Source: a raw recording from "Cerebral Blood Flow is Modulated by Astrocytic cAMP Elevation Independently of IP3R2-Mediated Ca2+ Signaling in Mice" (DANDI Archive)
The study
The authors ask whether a rise in astrocyte cAMP changes the diameter of brain blood vessels, and whether calcium release through the IP3 receptor type 2 (IP3R2) is needed. bPAC, a bacterial enzyme that makes cAMP under blue light, was expressed in mouse cortical astrocytes by AAV.

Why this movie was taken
It is one of many recordings in wild-type and IP3R2 knockout mice, not chosen for what it shows. This is an awake female knockout, about 15 weeks, with bPAC in astrocytes; somatosensory cortex seen from above, one-photon macroscope. Albumin-mScarlet labels plasma, so surface vessels are bright; cAMP and calcium are not imaged. Left: fluorescence. Right: change from the first 14 s (-5% black, mid-grey none, +5% white). Bright lines on both walls mean widening, dark lines narrowing, one of each movement; slow even brightening of all vessels can come from background bleaching. Blue light 14.2-15.2 s; its leak can dim all vessels during the pulse. Excerpt of 89.4 s, 150 frames, about 0.6 s apart, each averaging 3 raw frames; sideways shifts corrected, broad brightness changes divided out. Scale not recorded.

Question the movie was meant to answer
Without IP3R2, does vessel diameter change after the blue-light pulse and, if so, in which direction, where and when?

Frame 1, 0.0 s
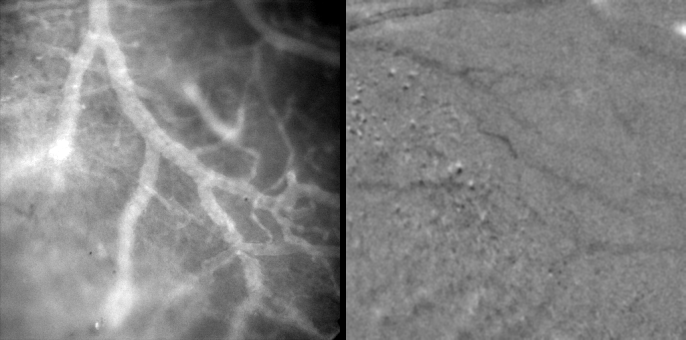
Surface vessels of the somatosensory cortex, filled with albumin-mScarlet, carry blood to and from the tissue below. The wide, branching trunks are probably venules and the thinner, less conspicuous vessels may be arterioles, but plasma label alone does not settle this. An arteriole's diameter is set by the tone of its smooth muscle; capillaries are controlled partly by pericytes. Astrocytes wrap penetrating vessels with endfeet and are known from other work to release vasoactive signals, often linked to calcium. Here the astrocytes carry bPAC, so the coming blue pulse should raise their cAMP, while loss of IP3R2 removes their main route for releasing stored calcium. The experiment therefore asks whether cAMP can move vessel walls without that route.

The system is now at rest, 14 s before the light. The large trunks sit close to their baseline width, with no paired lines on their walls. A few narrow tracks, including a sharp short one by the central trunk and one along a side branch, are slightly darker than their baseline mean. They are probably thin vessels a little narrower at this moment, as expected from spontaneous vasomotion in an awake animal. Paired bright-dark specks on one side indicate slight residual tissue motion, not vessel change.

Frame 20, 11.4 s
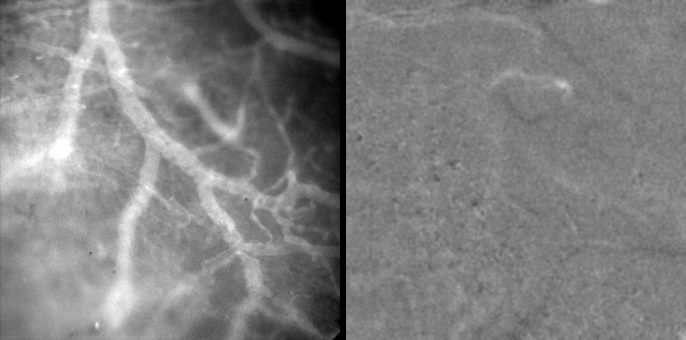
The cortex is still in its unstimulated state, and no vessel shows a sustained width change. The dark thin tracks seen at the start are gone within about 2 s, faster than the roughly 10 s cycle of vasomotion known from other work. I therefore correct my earlier reading: a brief change in plasma and red-cell content, or slight motion, fits at least as well as narrowing.

Near the end, a thin curved vessel by the short forked vessel brightens along its length, while a neighbouring thin arc darkens. Both are absent 1.8 s earlier. Each is mostly a single line rather than a pair on opposite walls, so probably plasma replaced red cells in one and red cells displaced plasma in the other, although a small dilation cannot be excluded. The large trunks dim faintly across their lumen around 9.6 s and recover, again without wall lines. With bPAC not yet activated, these fluctuations set the background that any light-evoked response must exceed.

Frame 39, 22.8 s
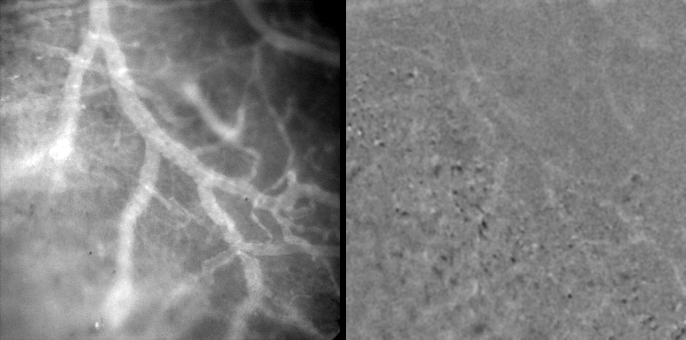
The blue pulse has come and gone, and 7.6 s after it no vessel shows a clear, sustained width change: the trunk and its descending branch stay on average within about 1% of baseline width, no more than their scatter before the light. The trunk and its branches dim together at 14.4 s, as expected from light leaking into the camera rather than constriction. Active bPAC should have raised astrocyte cAMP by now; in hippocampal neurons bPAC-driven cAMP currents peak about 1.2 s after a flash and halve in about 10 s (PMC8522238), but cAMP is not imaged here.

The thin curved vessel near the forked one brightens at 12.0, 15.0 and, with the widest pattern, 18.6 s. Each time, thin vessels near the trunk's top brighten too, while a track crossing the trunk darkens. The same pattern at 12.0 s precedes the light, so this is recurrent activity, probably changing plasma and red-cell content, rather than a response.

From 19.2 s, the upper trunk gains a little signal, mainly in the lumen and along the wall facing away from the fork, without a matching line opposite. A slight plasma gain, fading background or very early widening all fit, so a delayed response remains possible.

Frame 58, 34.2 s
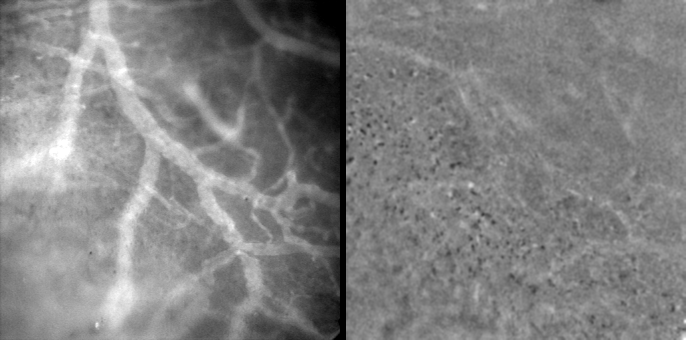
Up to 19 s after the pulse, the surface vessels still show no clear width change: the trunk is on average about 1% wider and its descending branch is unchanged, both within their scatter before the light. The faint gain in the upper trunk does not pass off. It strengthens to about 27 s and then holds along the wall facing away from the fork, while the lumen signal falls back by 34.2 s. Because the opposite wall gains much less, slow background fading or slight local filling explains it at least as well as dilation.

The long thin vessel beyond the fork rises and falls in slow swings. It is raised at about 24–26 s and again around 30–32.4 s, when its plasma signal peaks about 29% above baseline at 31.2 s and returns by 33.6 s. A swing of several seconds is compatible with spontaneous arteriolar vasomotion, although red-cell content remains a rival because no lasting increase in width accompanies it. Tissue texture beside the trunk shifts at 30.6 s, so movement may contribute.

A thin arc from the trunk over the forked vessel brightens at 28.8 s and is gone by 30.6 s, more like passing plasma. Nothing here is timed closely to the light, but a slower response remains possible.

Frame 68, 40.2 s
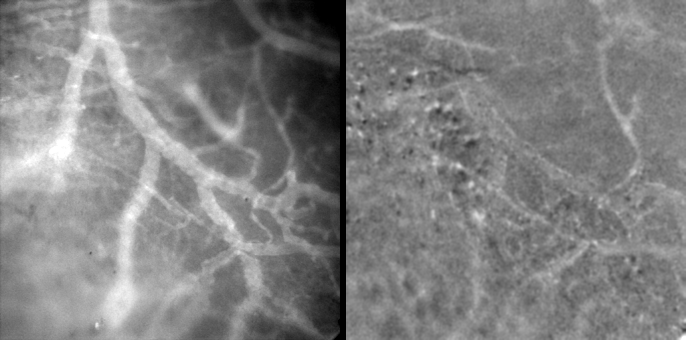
Several thin vessels brighten together 25 s after the pulse, more strongly than in the earlier swing at 30.6–31.2 s. The long thin vessel beyond the fork rises from 39.6 s and is about 31% brighter than baseline at 40.2 s, including its side twig. The thin vessels beside the top of the trunk and the narrow one at the trunk's lower junction also gain signal. Some of these could be arterioles that have begun to dilate, since such narrow walls may merge into one line. The trunk has only a faint line, mainly on one wall, so it has not clearly widened.

The tissue texture beside the trunk changes abruptly in the same frame, as it did at 30.6 s, so the mouse probably moved and the brain shifted. Movement is a strong rival cause: locomotion dilates surface arterioles of mouse somatosensory cortex within about 0.6 s (PMC7556878). A response to astrocyte cAMP is therefore not established. The brief brightening of fine vessels near the fork and trunk top at 35.4–36.0 s had faded by 37.2 s, like the earlier episodes.

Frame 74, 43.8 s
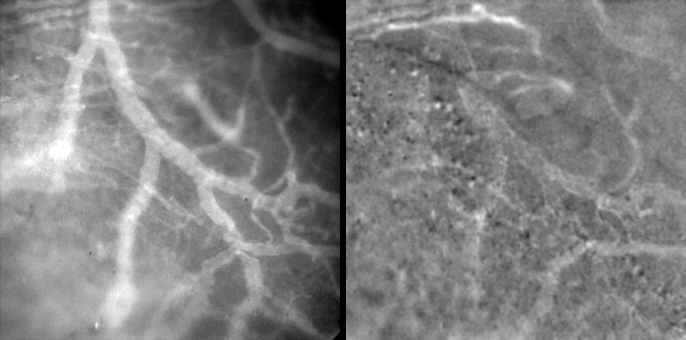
Thin vessels now stay brighter for seconds, not one or two frames, which makes arteriolar dilation more plausible. The long vessel beyond the fork climbs to about 45% above baseline at 41.4 s and declines gradually to about 22% by 43.8 s. Its measurable width hardly changes, so red-cell dilution is not excluded.

At the trunk's lower junction a short segment flares at 42.0 s, while the side branch leaving it is brighter along its length. The flare lasts one frame, so it is probably a plasma-rich stretch passing through the confluence and out along that branch, rather than wall movement.

The thin vessels at the trunk's top strengthen from 42.6 s, and at 43.8 s curved vessels near the forked one join in while the track crossing the trunk darkens. This is the same opposite-signed pattern seen at 12.0 and 18.6 s, so it needs no light-evoked cause. The trunk carries faint lines on both walls around 40.8–41.4 s, compatible with very slight widening, but they do not grow.

The tissue displacement persists, so movement or arousal remains as likely a cause as astrocyte cAMP, 29 s after the pulse.

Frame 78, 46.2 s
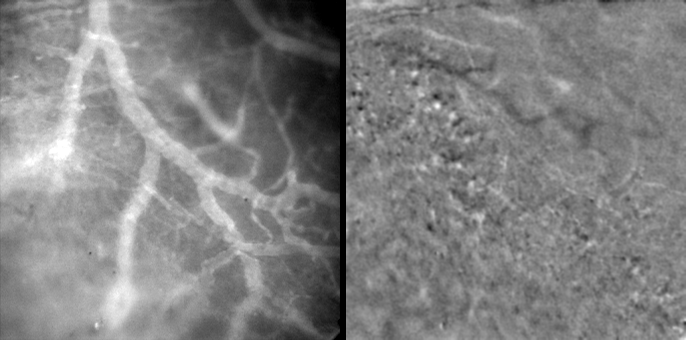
The thin vessels lose their raised plasma signal, but in two different ways. The long vessel beyond the fork fades over about 4 s, from its peak at 41.4 s to baseline at 45.6 s. That pace fits a swing of arteriolar tone that has reversed, as in vasomotion, rather than a held dilation. The vessels at the trunk's top and the curved ones near the fork instead drop out within 0.6 s at 45.0 s, as they did after 18.6 s. So abrupt an end suits red cells displacing plasma, or a small movement, better than smooth muscle regaining tone.

At 44.4 s a short, intense stretch appears in a thin tributary entering the trunk's lower junction, and it has mostly faded by 45.0 s. It probably is another plasma-rich stretch reaching this confluence, now from a different feeder than at 42.0 s.

At 46.2 s the track crossing the trunk darkens again, and a dark path appears between the trunk and the base of the forked vessel. These are single lines, so red-cell content explains them at least as well as constriction. The trunk is back near its baseline width. At 31 s after the pulse, no lasting diameter response is evident.

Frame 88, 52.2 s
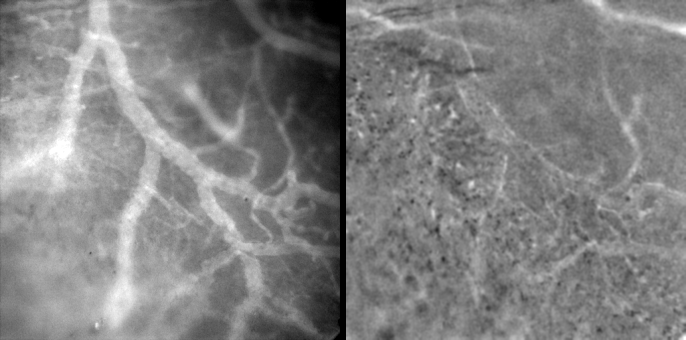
Several vessels show a steadier, shared change, the best evidence so far for slight widening, 32 to 37 s after the pulse. The long thin vessel beyond the fork brightens with its side twig from 46.8 s and stays about 33–41% above baseline to 52.2 s, though its width rises by only about 2%. The descending branch now measures 3–4% wider than baseline, more than its scatter before the light, mainly because a bright line has formed along its wall facing the trunk. The trunk carries faint lines on both walls of its upper stretch but is barely wider than before. Slight dilation of an arteriole, with passive filling of a draining branch, would fit.

The response is not uniform. The track crossing the trunk darkens at 47.4 s, almost recovers by 49.2 s, then darkens again, probably with changing red-cell content. The vessel at the far corner brightens along one edge, which tissue displacement could also cause. Delayed astrocyte cAMP signalling, arousal and spontaneous vasomotion all remain possible drivers.

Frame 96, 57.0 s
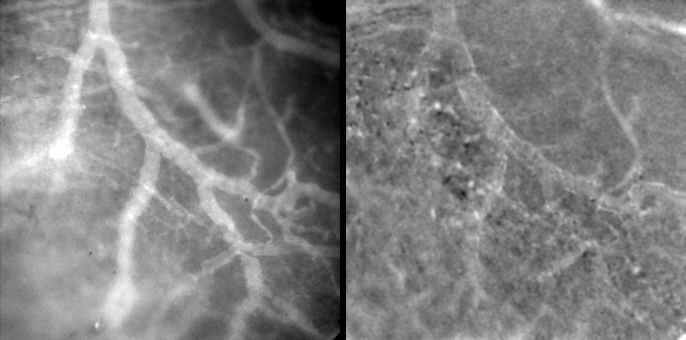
The thin vessels do not hold their plasma signal, so the gain I called steadier at 52.2 s was a passing episode, but a slow one. The long vessel beyond the fork stayed raised from 46.8 to 53.4 s, falls to about 13% above baseline at 54.6 s and returns to about 34% at 56.4 s. The narrow vessel at the trunk's lower junction follows the same course. Repeated rises near 31, 41, 50 and 56 s are intermittent swings at the pace of vasomotion, known in awake mouse cortex as transient bursts at 0.05–0.25 Hz (PMC12361817). Changes in red-cell content could look similar. The vessel beside the top of the trunk weakens from 54.0 s, and the dark track crossing the trunk has largely recovered by 55.2 s.

The trunk brightens across its lumen at 54.0–54.6 s, dips, then brightens again by 57.0 s together with its descending branch. The descending branch stays about 3–4% wider than baseline and the trunk about 2–3%, so slight passive filling is plausible beneath these fluctuations. Tissue texture softens at 57.0 s, suggesting renewed movement or focus change. At 42 s after the pulse, a cAMP-driven response remains unproven.

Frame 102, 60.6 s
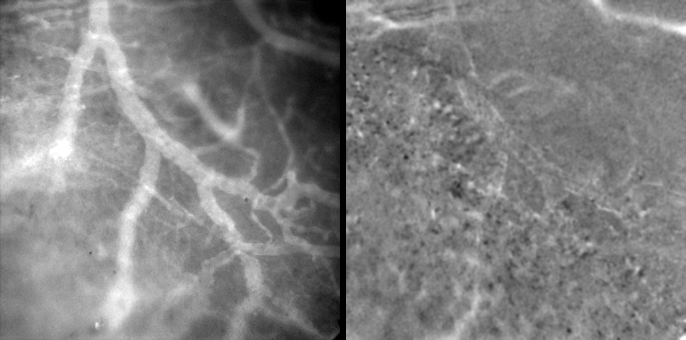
The trunk now gives its best evidence for slight widening: it is about 4% wider than at baseline, beyond its scatter before the light. Its lumen loses much of the extra plasma signal by 59.4 s, but faint bright lines remain on both walls of a short upper stretch through 60.6 s. Displacement alone should brighten one wall and darken the other, so a small dilation or passive filling is plausible there.

The thin vessels change faster and separately. The long vessel beyond the fork fades from 58.2 s and is near baseline by 60.0 s. The narrow vessel at the trunk's lower junction brightens at 57.6 s, then fades too. At 60.0 s the thin vessels beside the trunk's top gain signal, strongly by 60.6 s, while the track crossing the trunk darkens and fine curved vessels brighten nearby. This repeats the pattern seen before the light and probably reflects changing red-cell content. The descending branch and the far-corner vessel are also 2–3% wider than baseline, so the widening is small but may not be confined to the trunk. At 45 s after the pulse its link to astrocyte cAMP is unproven.

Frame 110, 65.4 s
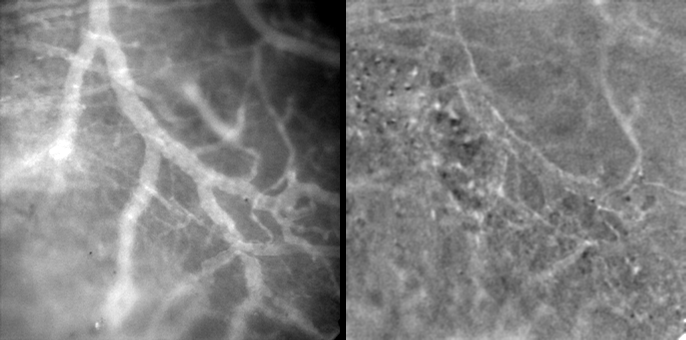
The vascular bed now shows a more coordinated change, suggesting slight dilation about 50 s after the pulse. The long thin vessel beyond the fork gains plasma signal progressively, from faint at 61.2 s to clear at 63.6 s and strongest at 65.4 s. A rise over several seconds suits smooth-muscle relaxation better than the earlier one-frame flickers, although a change in red-cell content remains possible. The narrow vessel crossing the lower venule-like branch and a side branch near the trunk's lower end are also brighter at 65.4 s.

The trunk keeps faint lines on both walls of its upper stretch, and the line on the wall facing the fork becomes more continuous. Part of what I called a thin vessel beside the trunk's top probably is this wall.

The fine curved vessels and the far-corner edge lose their signal by 62.4 s, so not every vessel participates. Tissue texture smooths at 64.8–65.4 s, so focus change or arousal competes with delayed astrocyte cAMP signalling; persistence is still needed.

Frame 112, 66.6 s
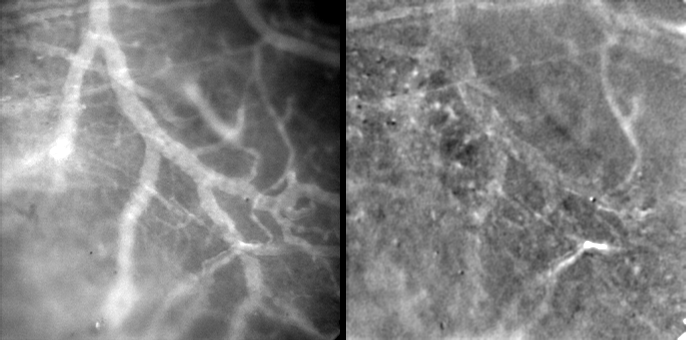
A plasma-rich stream probably now runs through the junction at the trunk's lower end, at the spot that flared at 42.0 s. At 66.0 s a short segment there brightens abruptly, with thin lines along the adjoining side branch; by 66.6 s the signal is stronger and extends down part of that branch. Onset within 0.6 s, on one side of the lumen, fits red-cell-poor plasma in a laminar stream, as expected in venules where tributaries join, better than wall movement.

The trunk's bright wall lines fade into diffuse lumen signal over the same 1.2 s, so the coordinated dilation I favoured at 65.4 s is less secure: smooth muscle would not usually regain tone so fast, and a focus change could either create or hide such lines. The long thin vessel beyond the fork stays raised, nearly 50% above baseline, the best remaining candidate for slight dilation. The thin track crossing the trunk and the far-corner vessel brighten at 66.6 s, while tissue texture shifts again, pointing to renewed movement. No clear cAMP-driven response is established 51 s after the pulse.

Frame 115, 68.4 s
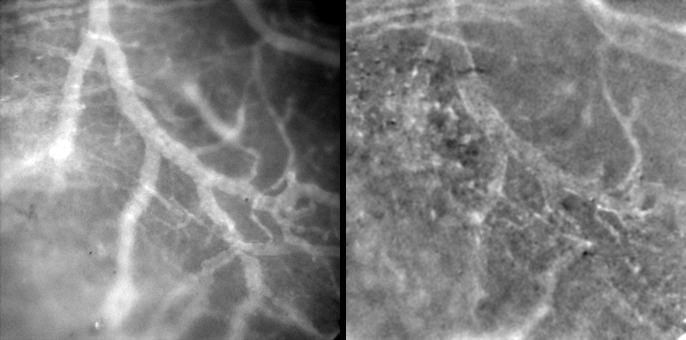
A plasma-rich bolus passes through the junction at the trunk's lower end and is carried away along the side branch, which supports my 66.6 s reading of flow rather than wall movement. At 66.6 s the signal is strongest at the junction. By 67.2 s it reaches far down the branch, and at 67.8 s it fills more of the lumen while the segment entering the junction from the opposite side clears. By 68.4 s the junction is nearly back to baseline and the remaining signal lies downstream. Blood therefore probably leaves the junction through this branch, as in a draining venule.

The trunk's upper stretch regains faint lines on both walls at 67.8–68.4 s. Slight widening is possible again, but lines that vanish and return within about 2 s could also reflect focus. The long thin vessel beyond the fork weakens in its upper part by 68.4 s, so its candidate dilation is fading, while the far-corner vessel brightens across its lumen. A coordinated response to astrocyte cAMP is still not evident 53 s after the pulse.

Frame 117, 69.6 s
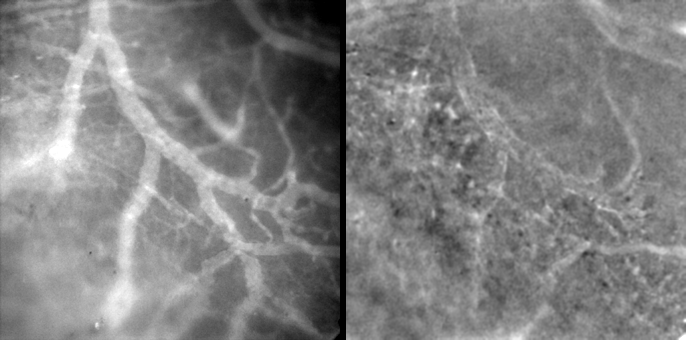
Another plasma-rich bolus enters the junction at the trunk's lower end, by a different tributary but with the same exit. The earlier one lit only a short segment at the junction itself before running down the side branch, and has largely cleared by 69.0 s. At 69.6 s the feeding vessel on the opposite side, only faintly raised 0.6 s earlier, is bright along its length, as is the start of the side branch. Plasma-rich blood arriving from different feeders and leaving by one branch supports a venous confluence that drains through the side branch; the uneven signal probably reflects red-cell-poor stretches rather than wall movement.

The other vessels lose signal. The long thin vessel beyond the fork keeps only a weaker line, mostly in its lower part, and its twig fades, so its candidate dilation continues to decline. The far-corner vessel dims too. The trunk's lumen fades, but faint lines remain on both walls of a short upper stretch, so slight local widening is still possible. Tissue texture beside the trunk shifts again, so focus remains a rival explanation. No coordinated diameter response is evident 54 s after the pulse.

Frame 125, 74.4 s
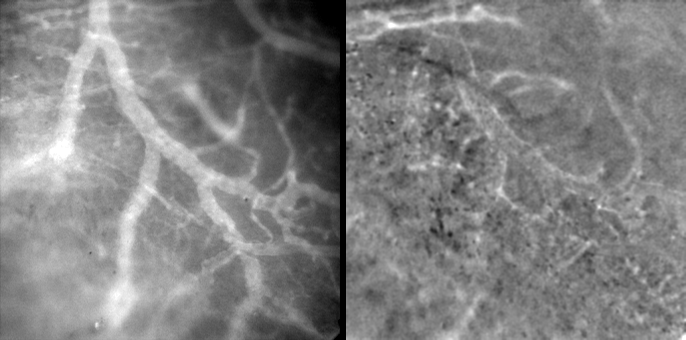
Thin vessels near the top of the trunk again change in opposite directions. Those crossing its uppermost end gain plasma signal from 71.4 s and are strongest at 74.4 s; the arcs between trunk and forked vessel brighten at 72.0 s, vanish by 72.6 s and return by 73.8 s; the track crossing the trunk darkens, most strongly at 74.4 s. The same vessels changed with the same signs at 12.0 s, before the light, and at 18.6 and 44 s. This is therefore a recurrent exchange of red cells and plasma, or a repeated small movement, rather than a delayed response to astrocyte cAMP.

The latest bolus fills more of its route at 70.2 s and has largely drained by 71.4 s. The long thin vessel beyond the fork peaks at 70.2 s, fades, then partly returns.

The trunk keeps faint lines on both walls of its upper stretch throughout and measures about 4–6% wider than baseline, as does its descending branch. Slight dilation or passive filling is thus more credible, and it persists while the thin vessels flicker. At 59 s after the pulse, a cause in astrocyte cAMP remains unproven.

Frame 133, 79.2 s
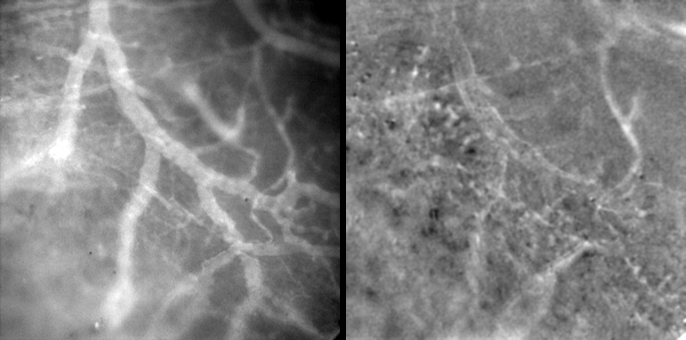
The vessels pass through a quiet phase and then gain plasma signal together. By 76.2 s the arcs, the dark crossing track and the long thin vessel beyond the fork have nearly returned to baseline, and the trunk's wall lines are weaker. The far-corner vessel is the exception, its signal strengthening from 75.0 to 77.4 s.

The long thin vessel then recovers over about 2 s, from 15% above baseline at 77.4 s to 57% at 79.2 s, already its highest level. Its measurable width rises too, by about 7%, which earlier episodes did not show. A red-cell change alone should brighten the vessel without broadening it, so arteriolar dilation is now the better reading. The side branch at the trunk's lower junction refills from 78.6 s, probably another plasma-rich stretch.

The trunk's lines sharpen on both walls at 78.6–79.2 s, its clearest sign yet of slight widening or passive filling, about 5% above baseline. A second thin vessel, crossing the trunk at another angle from the dark track, brightens meanwhile. The tissue texture softens too, so focus or arousal competes with astrocyte cAMP as the cause 64 s after the pulse.

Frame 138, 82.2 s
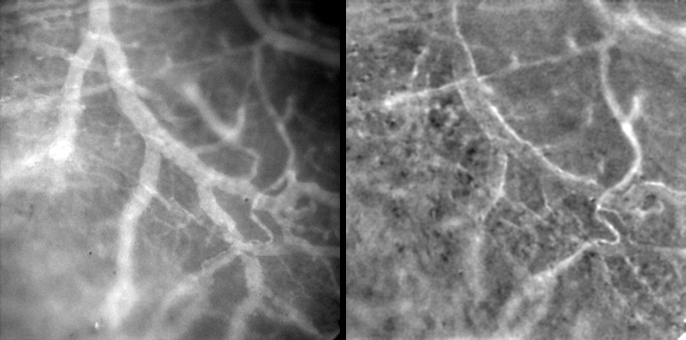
A connected set of thin vessels now rises together for 3 s, the strongest evidence so far for arteriolar dilation, 67 s after the pulse. The long vessel beyond the fork climbs from 57% to 89% above baseline and is about 11% wider. Its winding continuation to the lower junction appears from 79.8 s and is bright by 82.2 s. The vessel crossing the trunk's upper stretch, already visible at 79.2 s, strengthens in step and joins the top of the long vessel; its short side stubs may be penetrating branches. A shared, gradual gain with broadening suits smooth-muscle relaxation better than independent red-cell changes.

The wide vessels widen as well. The trunk reaches about 9% and its descending branch about 10% above baseline at 82.2 s, midway through their rise roughly 3 s after the long vessel, as expected if venules fill behind dilating arterioles. The trunk's line is strongest on the wall facing the fork, where an arteriole may run alongside. The forked vessel neither brightens nor widens, so a general plasma gain is unlikely.

A plasma-rich bolus crosses the junction at 80.4 s and leaves down the side branch by 81.0 s, much faster than the network's rise. The long delay leaves arousal or vasomotion as likely a cause as astrocyte cAMP.

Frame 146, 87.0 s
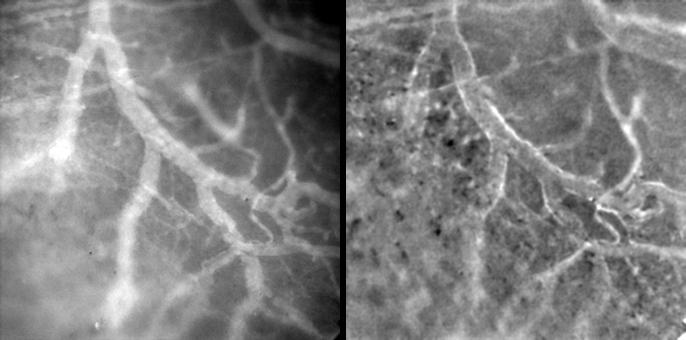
The surface network now holds a clear widening, 67–72 s after the pulse. The trunk peaks at about 11% wider than baseline at 84.6 s, its descending branch holds near 10–11%, and the far-corner vessel reaches about 7%, each well beyond its scatter before the light. In the upper trunk both walls move outward, more on the side facing the fork. Movement cannot widen a vessel on both sides, and the forked vessel stays unchanged, so true dilation or filling is the best reading.

The long thin vessel beyond the fork stays 68–89% brighter and about 9–13% wider through 86.4 s, then narrows slightly by 87.0 s, outlasting every earlier episode. The vessel crossing the trunk's upper stretch dips around 84.0 s with it and recovers by 85.8–86.4 s, so the two still behave as one branch system, probably arteriolar. Thin vessels near the trunk's uppermost end brighten at 84.0–85.2 s while the dark crossing track darkens, a repeat of the fast pattern known from before the light.

Tissue texture shifts at 87.0 s. Arousal, spontaneous vasomotion and astrocyte cAMP remain unseparated; swings of this size are ordinary in awake cortex, where resting arterioles vary by about 17% peak to peak (PMC7758068).

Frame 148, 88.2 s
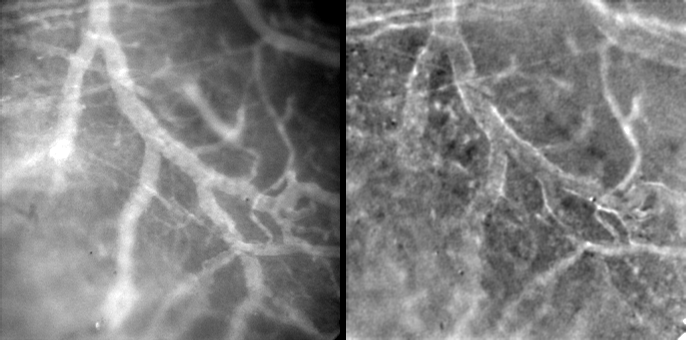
The widening begins to ease but does not end. The trunk falls from about 9% to 6% above its baseline width by 88.2 s and its line on the wall facing the fork loses contrast, while faint lines remain on both walls of its upper stretch. The descending branch stays about 9% wider and changes from a bright line on one wall to a more even gain across its upper lumen, so added plasma filling or refocusing is superimposed on a vessel that is still wide.

The long thin vessel beyond the fork keeps its raised plasma signal, though weaker than at 87.0 s, and its width drops from about 8% to 5% above baseline. An arteriole regaining some tone while the draining vessels empty more slowly would fit. Its winding continuation to the lower junction stays bright, and the far-corner vessel remains about 5% wider.

The long track crossing the trunk fades within 1.2 s, whereas thin vessels at the trunk's uppermost end brighten again, so the finest vessels still act separately. Tissue texture beside the trunk blurs, so movement or focus contributes to the changing contrast. At 73 s after the pulse, the widening is modest, widespread and late, and cannot be assigned to astrocyte cAMP.

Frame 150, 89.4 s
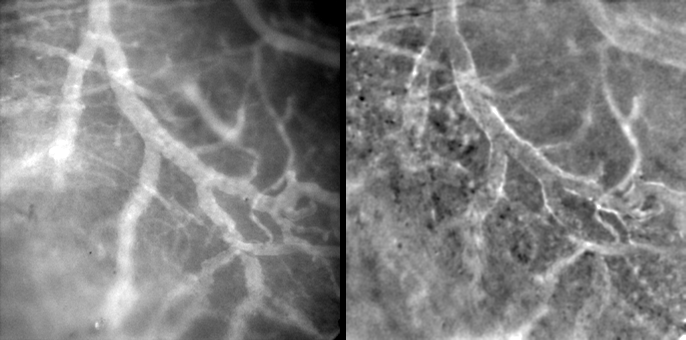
The surface vessels remain wider than at baseline when the recording ends, 74 s after the pulse, although the peak has passed. The trunk shows paired wall lines over its longest stretch so far, but it measures only about 5% wider than baseline, less than at 84–86 s. Its sharper edges therefore owe something to the tissue texture, which turns sharp and granular in the same frame as a bright-dark pair appears along a thin vessel at the trunk's top. Movement or refocusing probably enhances the lines. The descending branch carries lines on both walls near its origin and is still about 10% wider, and the far-corner vessel about 6%.

The long thin vessel beyond the fork loses signal in its upper part but keeps it below and in its winding continuation. A plasma-rich stretch drains down the side branch as its feeding vessel dims.

This recording therefore shows no clear prompt diameter response without IP3R2. A modest widening of several vessels comes about a minute after the light and is not over at the end. Astrocyte cAMP, arousal and spontaneous vasomotion remain unseparated as its cause.

